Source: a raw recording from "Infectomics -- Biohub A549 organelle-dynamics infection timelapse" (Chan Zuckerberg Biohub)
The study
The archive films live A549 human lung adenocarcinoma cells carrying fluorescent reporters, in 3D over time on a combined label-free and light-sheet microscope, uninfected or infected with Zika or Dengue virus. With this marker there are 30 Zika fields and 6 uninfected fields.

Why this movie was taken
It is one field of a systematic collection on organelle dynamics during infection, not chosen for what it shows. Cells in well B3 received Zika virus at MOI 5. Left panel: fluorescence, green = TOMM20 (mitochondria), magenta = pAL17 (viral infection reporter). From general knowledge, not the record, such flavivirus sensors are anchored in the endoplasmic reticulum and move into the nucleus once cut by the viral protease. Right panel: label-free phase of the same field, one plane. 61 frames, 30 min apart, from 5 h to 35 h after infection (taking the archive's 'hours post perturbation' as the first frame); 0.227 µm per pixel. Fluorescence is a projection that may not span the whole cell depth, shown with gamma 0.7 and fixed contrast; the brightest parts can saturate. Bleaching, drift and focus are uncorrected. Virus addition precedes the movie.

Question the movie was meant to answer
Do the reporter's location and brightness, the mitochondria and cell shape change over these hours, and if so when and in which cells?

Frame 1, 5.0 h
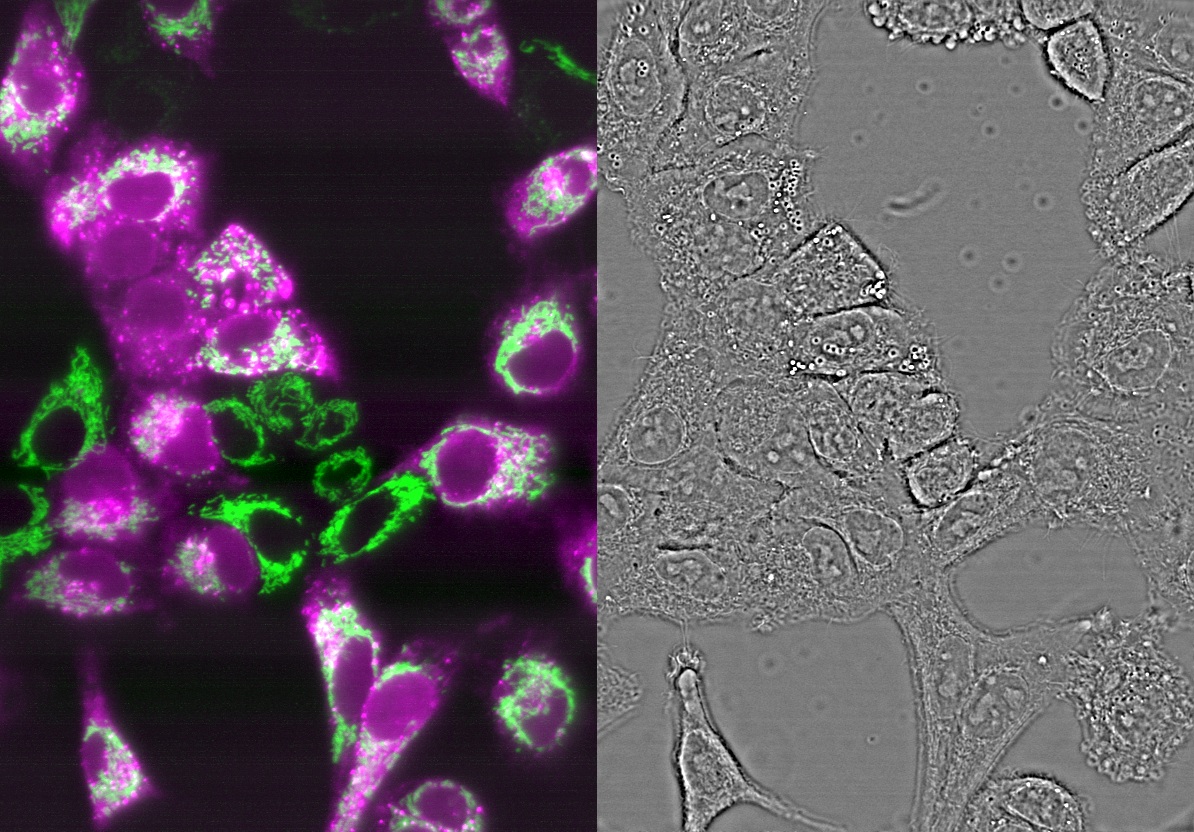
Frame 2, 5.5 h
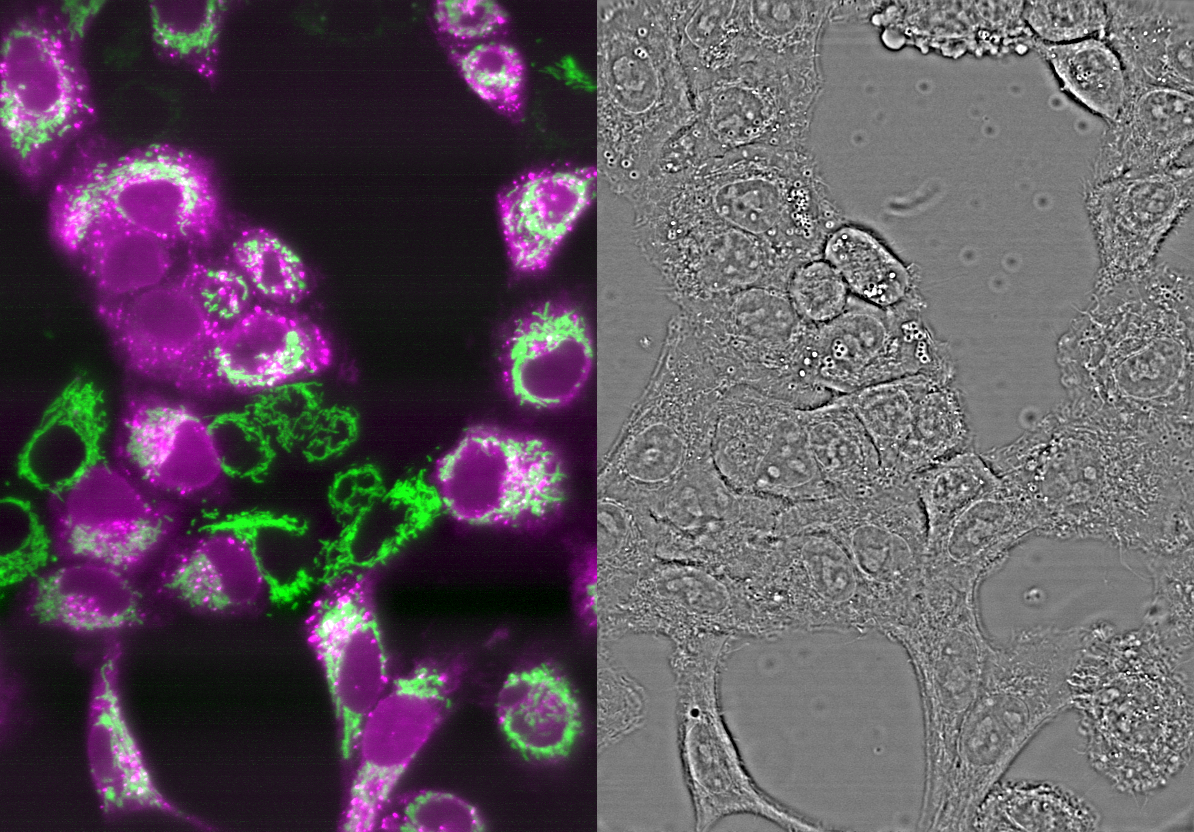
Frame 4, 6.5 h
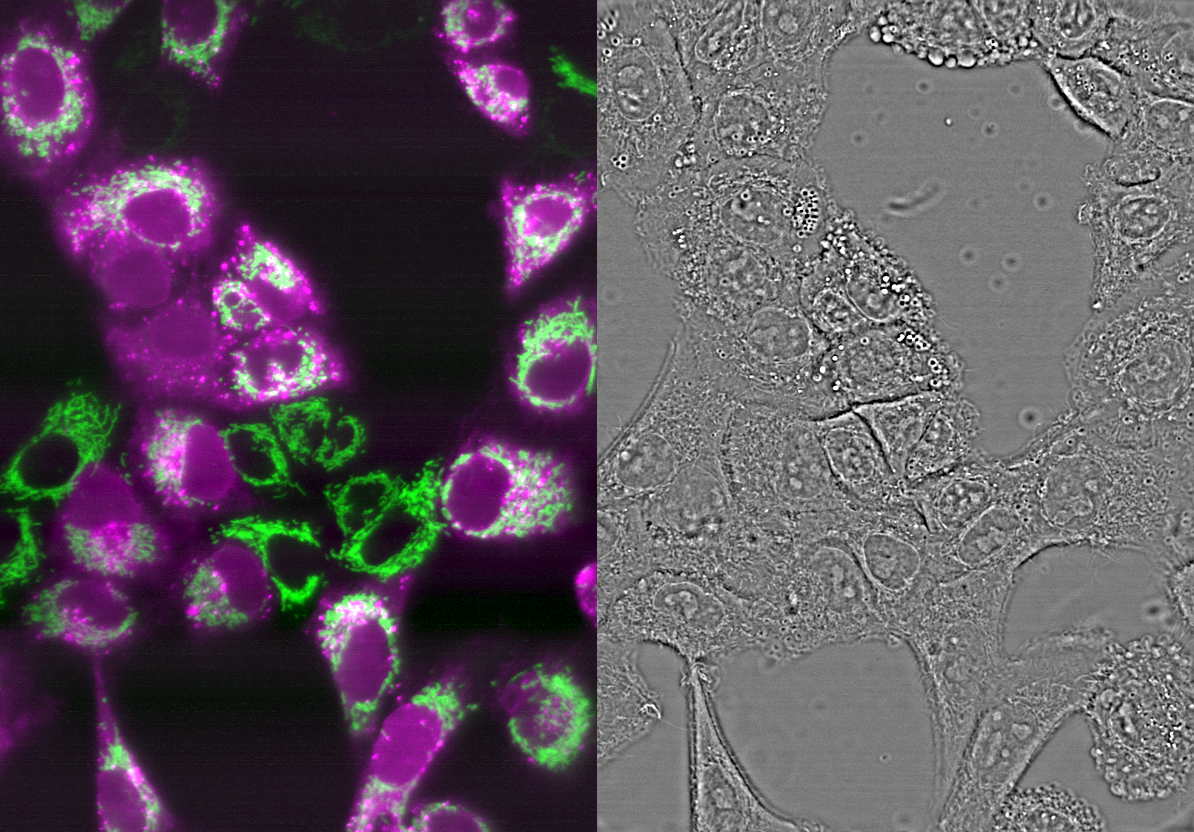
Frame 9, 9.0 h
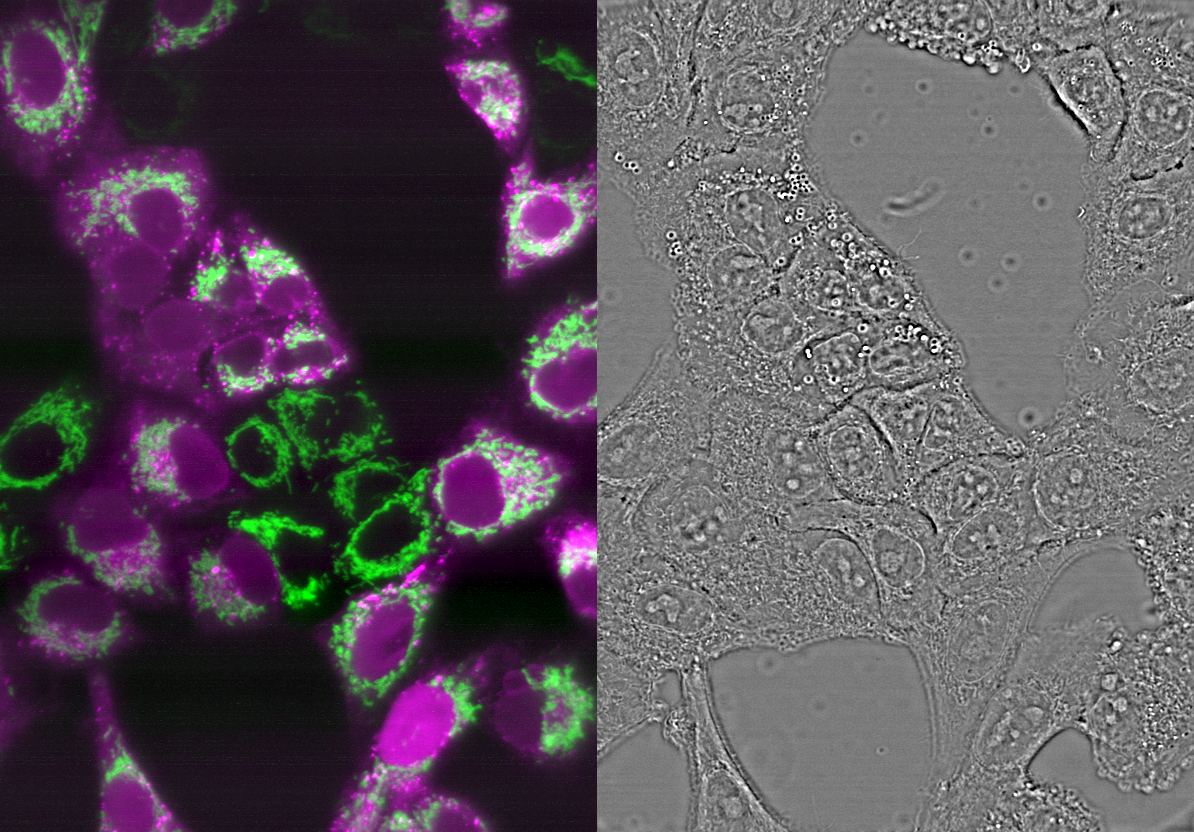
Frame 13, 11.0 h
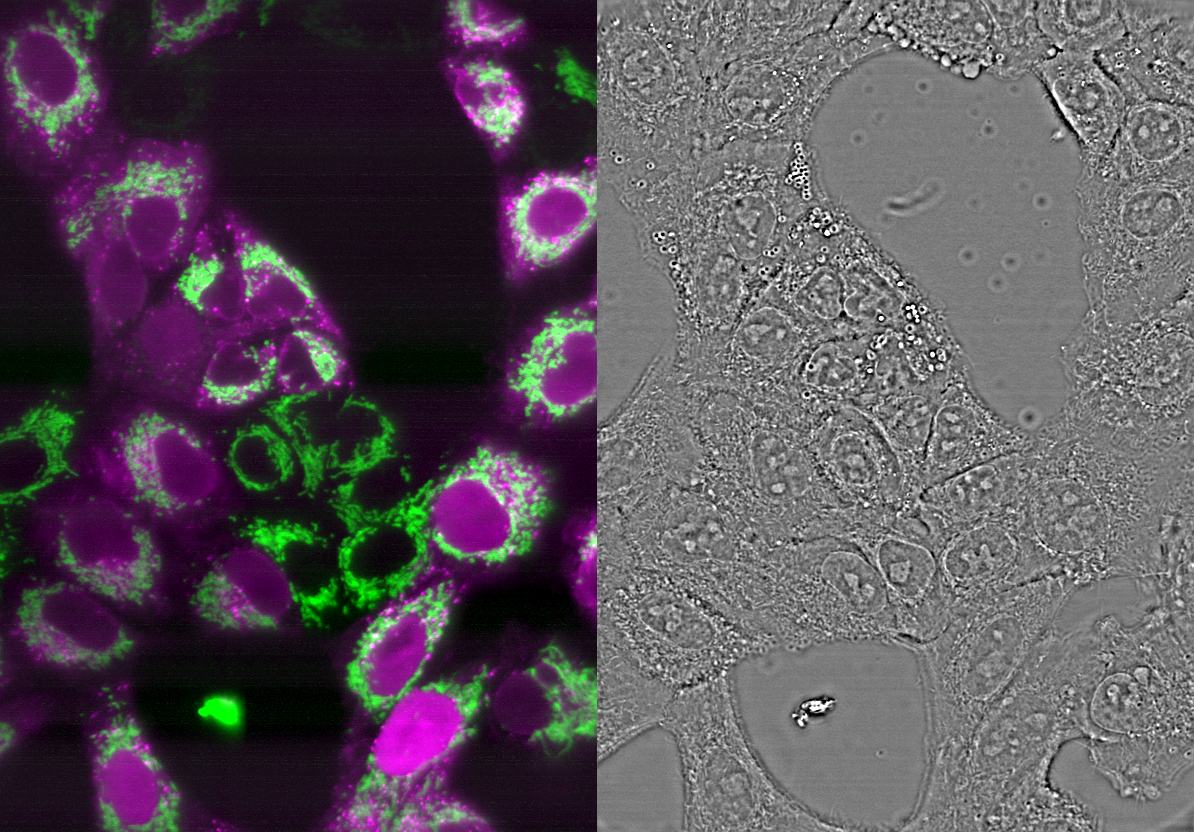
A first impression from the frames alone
A granule-rich lineage stays without sensor cleavage for 30 h inside a dying neighbourhood. Seen: two neighbouring cells packed with refractile vesicles and pAL17 clumps divide at about 5.5 and 7.5 h. All four daughters keep dim nuclei outlined by reporter to 35 h while adjoining cells bleb and die, and their mitochondria expand from caps into fuller networks. Inference: the founders may share a heritable state (interferon response, altered lipid or endolysosomal store, poor virus entry), or divided early enough to dilute or escape infection. The vesicles could be lipid droplets or endolysosomes; phase cannot say.

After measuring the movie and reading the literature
Granular cell pair's offspring escape Zika sensor signal
Two neighbouring granule-filled lung cells each divided soon after Zika virus was added, and all four daughters stayed alive without a sustained virus signal to 35 hours, but other granular cells did become infected, so the granules are at best a weak, unproven predictor.

Missing or adverse first. The granule link fails when contiguous clusters count once (p = 0.11), and no test of inheritance, interferon, entry or infection itself could be made. Blinded scoring and sister concordance were not done.

What is seen. At 5 h two adjacent cells hold clusters of refractile vesicles and bright reporter. The upper has divided by 5.5 h, the lower by 7.5 h. Four of four daughters, followed to 35 h, keep nuclei darker than their surroundings with a reporter-outlined rim; ratios end at 0.30-0.42. Neighbours N1, N3 and N4 reach 2.3, 3.0 and 1.3 by the same measure and die. Against this clean picture, one daughter reads 0.7-0.9 in mid-movie, probably mismeasured where its nucleus abuts its sister's, and neighbour N2 dies without a clear shift. Mitochondria do not expand overall: measured area falls in all four, with one re-spreading after a dip. One daughter rounds up at 35 h, apparently for mitosis.

What it means. In A549 cells with a similar Zika sensor, cells without nuclear signal typically did not die (PMC5850402), so survival is expected. Nor is non-shifting rare: 19 of 40 founders scored in four Zika fields, 4 of 13 here. Vesicles do not guarantee it. N1 has them, shifts and dies. In B4 the most granular cell (count 43) divides early and its daughters turn nuclear, while its less granular neighbour (count 18) divides and both daughters stay negative.

A weaker form remains open. Eight of 10 founders with at least 20 vesicles stayed unshifted, against 11 of 30 others (p = 0.03), but p = 0.11 without these two founders and 0.60 at a threshold of 40. Stratified AUC is 0.76 (p = 0.007), 0.73 without this movie (p = 0.053), 0.68 with clusters collapsed (p = 0.11), and 0.65 with both (p = 0.29). Vesicle count also tracks reporter brightness. Similar islands exist in an uninfected field.

Could the display produce it? The projection can lay cytoplasmic reporter over a nucleus or miss depth, shifting ratios, but neighbours shift in the same frames and rims persist for hours, so it is unlikely to create the contrast. Phase is one plane: vesicle counts depend on focus and the disc can include neighbours' vesicles, so the association is vulnerable.

Verdict: a real outcome in one pair of founders, best read as infection heterogeneity.

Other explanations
1. Granule-rich state protects, about 15%. For: 8 of 10 against 11 of 30, above; induced lipid droplets lower Zika replication in astrocytes (PMC8280141). Against: 2 of 10 granular founders shift. B4 cell b, the most granular there (count 43), divides and both daughters turn nuclear by about frames 14-20, with one cell in that group later blebbing; N1 shifts and dies. AUC within B4 is 0.50, and the association is lost after cluster collapse. Identity and causation cannot be tested here.

2. Early division dilutes or escapes infection, about 10%. For: both founders divide by 7.5 h; B4 cell c and B2 cell F divide early and stay unshifted. Against: B4 cell b divides early and shifts; M13 divides near 14 h with a bright nucleus and later dies. Division time against fate was not counted across cells.

3. Sensor insensitive because abundant pAL17 hides the cleaved part, about 10%. For: vesicle count correlates with reporter brightness (rho 0.44, p = 0.005). Against: brightness does not predict fate (p = 0.26), bright N1 shifts, daughters live. No independent infection stain exists to exclude it.

4. Artefact of tracking, projection or display, about 5%; see full report.

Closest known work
Nearest: PMC5850402 (passages read): A549 Zika sensor clones imaged live. Same: translocated cells mostly die; cells without translocation typically do not. Left as new here: one recorded two-founder, four-daughter case, and a weak unproven association with vesicles. Nothing on granules, lineage or mitochondria was in the passages read.

PMC8280141 (passages read): oleic-acid-induced lipid droplets raise interferon and lower Zika RNA in astrocytes. Differs: droplets induced and stained, different cell type, no lineages.

PMC5085087 (abstract opening only): long-term A549 culture forms multilamellar bodies; a candidate identity for the vesicles. No virus in what I read.

PMC7290589 (abstract only): interferon strongly restricts Zika in A549. 

PMC10374626 (abstract only): cell state predicts herpes simplex infection in single cells. Different virus.

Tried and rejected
The single-lineage reading: M5 and M16 also stay unshifted.
Granules as an absolute marker: 2 of 10 granular founders shift, N1 and B4 cell b.
Reporter brightness as predictor of fate: p = 0.26.
Mitochondrial expansion: areas fell in all four daughters.
A threshold of 40 vesicles gives no association (2 of 3 against 17 of 37, p = 0.60).
Trackers drifted on edge or dividing cells; those and ambiguous fates (N2, M1, M6, M11, M15 and others) were left out of the statistics, which may bias them.
Not run: blinded scoring, sister concordance against unrelated neighbours, division time against fate, nuclear ratios in uninfected cells, movie A4.

